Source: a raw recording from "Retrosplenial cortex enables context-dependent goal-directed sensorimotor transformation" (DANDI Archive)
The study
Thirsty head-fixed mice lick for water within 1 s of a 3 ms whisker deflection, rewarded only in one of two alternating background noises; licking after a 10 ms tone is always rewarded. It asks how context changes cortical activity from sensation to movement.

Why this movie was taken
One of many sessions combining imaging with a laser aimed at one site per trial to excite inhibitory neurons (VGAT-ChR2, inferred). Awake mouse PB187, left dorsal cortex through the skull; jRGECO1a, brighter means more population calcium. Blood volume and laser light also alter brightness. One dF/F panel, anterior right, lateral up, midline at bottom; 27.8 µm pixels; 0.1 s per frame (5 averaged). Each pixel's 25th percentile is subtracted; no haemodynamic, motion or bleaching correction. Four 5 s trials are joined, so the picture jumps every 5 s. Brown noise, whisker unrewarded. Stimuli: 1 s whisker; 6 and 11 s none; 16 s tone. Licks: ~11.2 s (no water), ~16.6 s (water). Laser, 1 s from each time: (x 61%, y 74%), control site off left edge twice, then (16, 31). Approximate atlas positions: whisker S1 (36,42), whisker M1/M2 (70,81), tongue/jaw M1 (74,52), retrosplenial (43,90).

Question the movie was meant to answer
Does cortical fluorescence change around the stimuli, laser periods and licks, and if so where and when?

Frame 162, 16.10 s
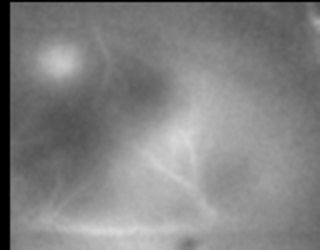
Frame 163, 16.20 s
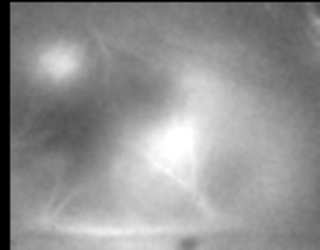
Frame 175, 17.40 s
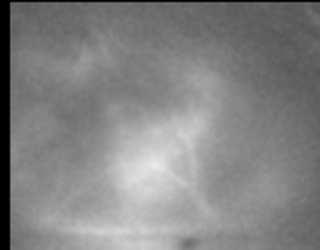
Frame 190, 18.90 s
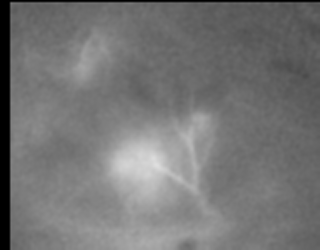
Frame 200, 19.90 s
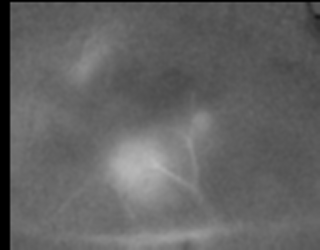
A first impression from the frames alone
After the rewarded lick, activity moves to a different, fixed posteromedial focus that lasts about 2.5 s. Seen: the limb and tongue/jaw pair active at 16.2-17.0 s gives way by 17.4 s to a rounded focus farther back and nearer the midline. It stays in one place, flares at about 17.6, 18.2-18.7 and 19.1-19.5 s, and is still visible at 19.9 s. No earlier patch in the movie stays fixed this long. Inference: a population may be engaged after reward, through posture, hindlimb bracing during drinking or outcome-related parietal activity. It does not look like simple decay of the lick response, because the location changes. Slow blood or optical effects could prolong it.

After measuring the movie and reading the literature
Hindlimb-area cortex stays active after rewarded licking
In three of three complete rewarded trials from one mouse, a patch of cortex near the expected hindlimb area, in this clip already bright before the first lick, stayed bright for a second or more after its neighbours faded; why is untested, though drinking and body movement are the simplest guess.

The tests that would settle the cause, body video and all lick times, were not available, so the cause is untested. Between 17.1 and 19.9 s the brightest cortex is a round patch, about 0.8 mm in half-width, some 0.9 mm behind and medial to the peak seen around the lick. From the atlas points supplied it lies where hindlimb or adjacent trunk cortex is expected; that is an inference.

Activity does not move to a new focus. These pixels rose together with the anterior focus at 16.1 s, had reached 11.4% by 16.2 s, before the first lick at 16.6 s, and stayed mostly near 10-11% until 19 s. The anterior focus fell from the display ceiling of 12.5% to under 5%. A broad response narrowed and left its hindmost part exposed. Local contrast of that part rose from about 3% to 4-5%, but the flares are largely shared with other regions, at correlations of about 0.7 with the anterior ROI and also with a vein.

The persistence repeats in the same mouse: runs of 1 s or more follow three of three complete rewarded trials in PB187, one of them without laser, against none of four in PB188 and PB185. One of four unrewarded-lick trials (PB185, 1.3 s), none of eight no-lick trials and none of four tdTomato trials, one with a lick, show it. A different baseline keeps these counts but lengthens the shorter PB188 runs to 0.5-0.9 s and reveals 0.6 s after an unrewarded lick in PB187. Removing a vein signal leaves two of three PB187 trials. In other4 a plateau near 10% collapses to 2.8% within 0.6 s, which argues against a slow blood tail, yet a vascular or glare contribution is not excluded.

The best explanation is continuing drinking and movement or bracing of the hind body, about 70% likely. The unrewarded case shows that water is not necessary in PB185. In PB187 the contrast of three rewarded with two unrewarded trials leaves a reward-state signal possible, not favoured.

The percentile subtraction and averaging cannot create the shift, but the clipped scale and the short excerpts limit amplitudes, durations and rates.

The source passages and captions I read concentrate on the first 120 ms and track the face, and do not report this patch. PMC7332290, opened, already shows sensorimotor activation during licking and reward collection and hindlimb-cortex signals that covary with hindlimb movement. What is left as new is small: the hindlimb part outlasting the rest, in three trials of one mouse.

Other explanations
1. Reward or outcome signal beyond movement (about 0.12). For: 3/3 rewarded against 0/2 unrewarded licks in PB187 by the median rule. Against: already high before the lick and water; 0/4 rewarded trials of 1 s or more in the other mice; 1/2 unrewarded in PB185. Test needed: many trials with licking and body movement matched; not possible here.
2. Haemodynamic, glare or motion effect as main cause (about 0.13). For: no correction; veins brighten; flares correlate 0.67 with the vein ROI; vein regression cuts main from 2.8 to 1.4 s and other6 to 0.3 s; the tdTomato rewarded trial has a small positive difference, 0.4-0.7%. Against: main and other4 keep 1.4-1.5 s; round patch with flares of 0.1-0.5 s; 0.6 s fall in other4; no tdTomato run; little displacement. The regression is crude, as the vein ROI also holds calcium signal, so it is not a true correction.
3. Rebound or light effect after laser offset at 17.0 s (about 0.03). Against: spot far away at x 16%, y 31%; activity precedes offset; repeats without laser in other4.
4. New, separate focus switched on after the lick (about 0.02). Against: rises together with the anterior ROI at 16.1 s.

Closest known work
Nearest: PMC7332290 (opened): head-fixed mice licking for water, GCaMP widefield. Same: sensorimotor response during licking and reward collection; hindlimb-cortex and ALM traces covary with hindlimb and tongue video; initial limb/motor response on unrewarded no-go licks, without later high licking and frontal activity. Differs, and left as new: in the passages read, no selective outlasting of the hindlimb part after the forelimb/orofacial part decays; here that rests on 3 trials of one mouse.
PMC8285666 (opened): whisker-to-lick delay task; limb/trunk areas and PPC rise during the delay. Same: limb/trunk recruitment in a licking task. Differs: before the lick, not after reward.
PMC4909937 (opened): water rewards activate sensorimotor areas expected for licking and drinking; GFP mice kept a smaller hindlimb-seed correlation that the authors link to haemodynamics and local connectivity, a caution here. Differs: no time course of this kind in the passages read.
PMC8324299 (not opened; abstract): widespread movement-related activity across dorsal cortex. Differs: wheel task.

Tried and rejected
New onset after the lick: rejected. Frame drift: vein-region shift 0.4 px or less. Laser rebound: repeats without laser. Whole-panel brightening: local contrast grows while the panel mean falls from 5.4% to 2.4%. Processing: percentile subtraction, 5-frame averaging (15 in other4) and joining trials cannot move a patch within one trial; changing the baseline keeps the 3/3 result. But the clipped scale hides the anterior peak, so the early relation between the two ROIs and the size of the decay are uncertain, and the cut at 20 s (and other6 at 10 s) hides the true duration; selected excerpts cannot give a rate. 'No earlier patch here': a weaker patch lies near it at 0.0-0.7 s of the no-lick whisker trial, before the stimulus, outside the post-event windows counted. Literature searches for post-reward hindlimb or parietal activity gave no closer paper.

